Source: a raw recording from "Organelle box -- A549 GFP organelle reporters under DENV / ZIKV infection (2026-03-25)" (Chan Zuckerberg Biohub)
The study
Live A549 human lung adenocarcinoma cells, each well carrying one GFP-tagged marker (NPM1, H2BC21, ACTB, SLC3A2 or G3BP1), were imaged in 3D on a spinning-disk confocal every 6 h. There were four conditions: two uninfected replicate wells, one with Dengue virus and one with Zika virus.

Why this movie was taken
It is one field of uninfected control well A5, a comparison for the infected wells with the same marker. It is one of many routine fields, not chosen for what it shows. Left: GFP-tagged G3BP1, listed as a stress granule marker, as a maximum projection that may not span the cells' whole depth (gamma 0.7, fixed contrast; the brightest parts can saturate). Right: label-free phase reconstructed from brightfield, one plane. Only 4 frames, at 0, 6, 12 and 18 h after the first; filming began a few hours after virus was added to the infected wells. Scale 0.353 µm per pixel, so each panel is roughly 210 µm wide. Cells can move, divide or detach unseen between frames. Bleaching, drift and focus are not corrected. Fields of one well may overlap.

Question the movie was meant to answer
Without virus, how is GFP-G3BP1 distributed in the cells, and do its pattern, or the cells' number, shape or arrangement, change over 18 h?

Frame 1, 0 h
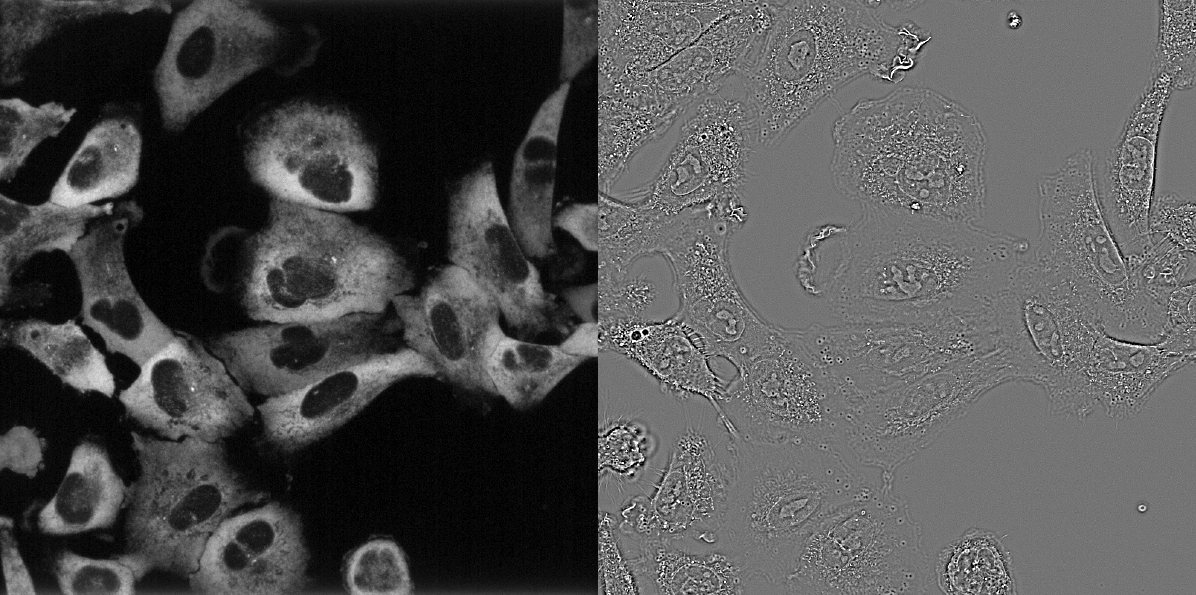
G3BP1 is an RNA-binding protein that, in unstressed cells, stays dispersed in the cytoplasm. In other work, when stress stalls translation initiation, mRNAs released from ribosomes bind G3BP1 and drive it to condense into stress granules. Flaviviruses such as Zika are reported to interfere with this response (PMC6613768), so these uninfected A549 cells show the baseline against which the infected wells are judged.

At this point the cells look largely unstressed. G3BP1 fills the cytoplasm almost evenly and is mostly kept out of the nuclei, which stand out as dark ovals. Small dark gaps in the cytoplasm are probably vesicles or other organelles that exclude the protein. Roughly a third of the 26 or so cells hold one or a few tiny bright puncta beside or over the nucleus; these could be small G3BP1 condensates or other aggregates, but no cell is filled with granules. G3BP1 level differs from cell to cell, from expression or cell thickness.

The cells form a loose, subconfluent sheet, spread and touching in places, with open substrate to move into. Several nuclei are lobed or apparently multiple, and the label-free view resolves nucleoli. The large central cell extends a curved, ruffle-like margin containing little G3BP1, consistent with a thin protrusion. Two compact cells differ in what they could be. The one cut by the lower edge keeps a clearly outlined, two-lobed nucleus, so it is not in mid-mitosis and is probably just poorly spread. The blebbed one at the left edge shows no nuclear void and is ringed by fine fibres, so it could be dividing or dying.

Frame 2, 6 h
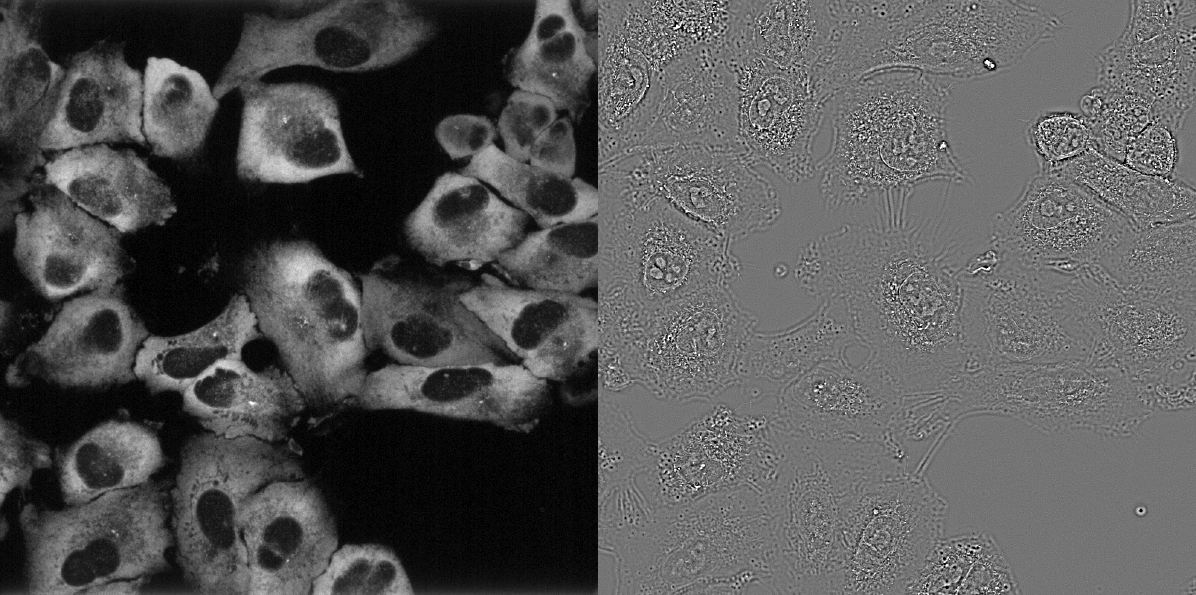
The uninfected cells have stayed motile without mounting a stress granule response. G3BP1 is still spread through the cytoplasm and largely kept out of nuclei. Again about a third of the cells carry one small punctum or cluster of puncta, often beside the nucleus, rather than the many scattered granules expected of widespread translational arrest. Their nature remains unclear.

The two large central cells that touched at 0 h have apparently moved apart, their nuclei now nearly 60 µm from each other instead of under 40 µm. In the label-free view, fine strands span the gap below the upper cell, consistent with retraction fibres left where its rear pulled free of adhesions. The lower cell reaches into the gap with a thin sheet nearly devoid of G3BP1 signal, probably because it holds little cytoplasmic volume.

Three small, compact cells now cluster at the upper right. They could be recent daughters, but no division was caught and cells may have migrated in. Near the bottom edge, the rounded cell of 0 h has spread; the same two-lobed nucleus and nearly the same place make it very probably the same cell, so it was poorly spread rather than dying.

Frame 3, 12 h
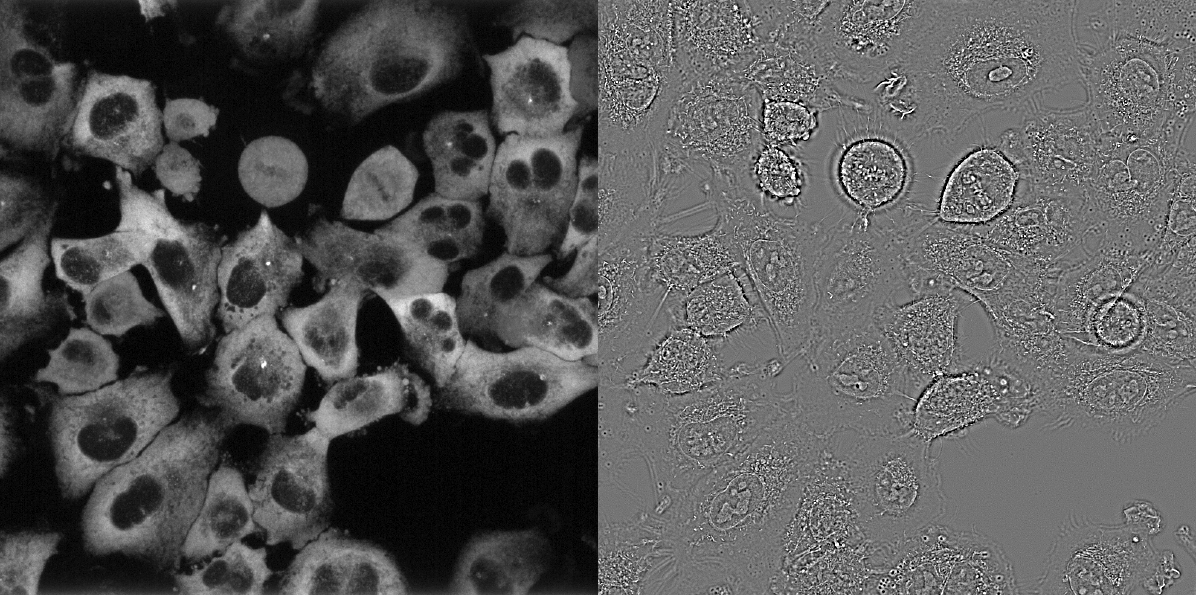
The uninfected cells are now dividing. One has rounded into a sphere about 24 µm across, with fine fibres radiating from it in the label-free view, consistent with retraction fibres that keep a mitotic cell anchored. G3BP1 fills this cell evenly except for a faint central bar, as expected once the nuclear envelope has broken down and only the aligned chromosomes exclude the protein; this is probably metaphase. A neighbour, less fully rounded, has a similar oblique bar and is probably also in mitosis. Two small, blebbed cells side by side, each with a faint, small nuclear void, could be recent daughters re-forming their nuclei, though their division went unseen and blebbing also occurs in dying cells. A third rounded cell appears only in the label-free view, lying among or over spread cells toward the right, with no matching bright sphere of G3BP1. It may sit above the projected slices, so whether it is mitotic or detaching is unclear.

More cells now occupy the field, about 41 against 30 at 6 h, through division, migration or both. Yet the area filled by G3BP1-bearing cytoplasm has barely grown, because many of the cells are small or rounded. The central gap is only partly filled, and open substrate remains around the mitotic cells and toward the lower right.

Two vacuole-rich cells, each with a bright punctum beside or over the nucleus, resemble the pair at 6 h. If they are the same cells, the puncta may be persistent aggregates rather than a transient stress response. No cell shows widespread granules.

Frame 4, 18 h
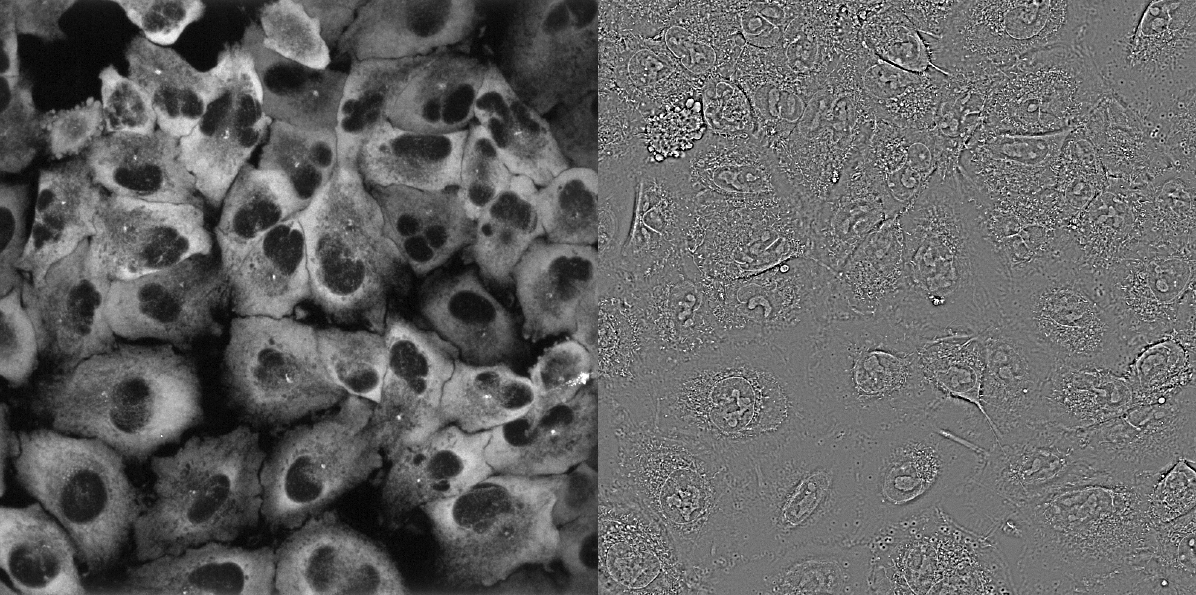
The uninfected cells have closed into a nearly confluent sheet and still show no widespread stress granule response. About 51 cells, against 41 at 12 h, now cover roughly 80% of the field with G3BP1-bearing cytoplasm, up from under 60%; this is the largest gain of any interval. G3BP1 remains diffuse in the cytoplasm and largely excluded from nuclei. Small puncta, often beside the nucleus, are now seen in about half of the cells rather than a third, usually one or a few per cell. That rise is modest per cell, and it could come from crowding, age in culture or a change in which slices are projected; it is not broad condensation.

The large open area has filled with spread cells that meet along narrow borders, through some mix of division, migration and spreading. Both probable mitotic cells are gone from view. Mitosis usually takes about an hour, so they have probably divided, but their daughters cannot be identified.

Near the upper left, one small cell is covered in bleb-like spheres in the label-free view, suggesting it is dying. If it is one of the small blebbed pair from 12 h, some 40 µm away, that weakens their reading as healthy daughters. A compact cell at the right edge carries bright G3BP1 clumps along its border, perhaps local stress, aggregates or debris. Lobed and apparently multiple nuclei remain common, so in this well they owe nothing to virus. The cell at the bottom edge has kept its two nuclear lobes since 0 h, so this shape can be stable for 18 h.

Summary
G3BP1 binds RNA and, in other work, condenses into stress granules when mRNAs are released from stalled translation. In these uninfected A549 cells it stayed mostly dispersed in the cytoplasm and largely out of intact nuclei, so no sampled frame shows a broad stress granule response. At 0 h the cells formed a loose sheet with open substrate. By 6 h they had rearranged: two central cells had apparently separated, leaving probable retraction fibres, and thin, G3BP1-poor margins reached into the gaps. At 12 h one cell was rounded and probably in metaphase, and a neighbour was probably also mitotic; G3BP1 was even throughout both except for a faint bar where chromosomes probably excluded it. Cell number had risen by then, but open substrate remained. Most of the closure came between 12 and 18 h, when the sheet became nearly confluent through some mix of division, migration and spreading. At 18 h one cell was blebbing and probably dying, and a compact cell at the right edge carried bright G3BP1 clumps, while its neighbours stayed largely diffuse.

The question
The movie answers the distribution question clearly for this field: all four frames show diffuse cytoplasmic G3BP1, low in nuclei, with at most a few small puncta in most cells. The pattern does not change broadly. Detected puncta number about 19, 25, 30 and 60 over the four frames, some of them cell-edge detail; per cell this is about 0.7 to 0.8 until 12 h and 1.2 at 18 h, a modest late rise. Puncta counts also rose with cell cover in three other uninfected fields. The same count climbed from about 46 to 194 in a Zika field, where many cells filled with bright granules, and granule-filled cells also appeared in a Dengue field, so such a response would have been noticed here. Cell number roughly doubles, about 26, 30, 41 and 51 including cut-off cells, and G3BP1-bearing cytoplasm goes from about 42% to 80% of the field, with the largest step after 12 h. The causes are answered only partly, because 6 h gaps hide divisions, migration and short-lived granules. One field cannot establish a virus effect or well-to-well variation.

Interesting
1. Small bright puncta often sit beside the nucleus, in all frames, in about a third of cells at first and about half at 18 h. They could be G3BP1 condensates, aggregates near the centrosome, or autofluorescent lysosomes. Their presence is fairly certain; their identity and persistence are not. Imaging untagged cells, staining for PABP1, pericentrin and LAMP1, and adding cycloheximide, which inhibits stress granules (PMC10824102), would separate these.

2. Many cells have lobed or several separate nuclear voids, present from 0 h and in both uninfected wells. This could reflect chromosome missegregation, failed cytokinesis or a trait of this line. A projection can merge or split lobes, but the label-free view outlines two nuclei in some single cells, and one cell at the bottom edge keeps its two lobes through all four frames. Imaging the H2BC21 line every few minutes, with lamin staining, would test how they arise.

3. The two probable mitotic cells at 12 h lack obvious puncta, though several neighbours have them. Condensates may dissolve in mitosis, since the kinase DYRK3 promotes disassembly of stress granules and, on entry into mitosis, of splicing speckles (PMC8097338), or these cells may never have had any. With two cells this is only a hint; tracking puncta through division would test it.

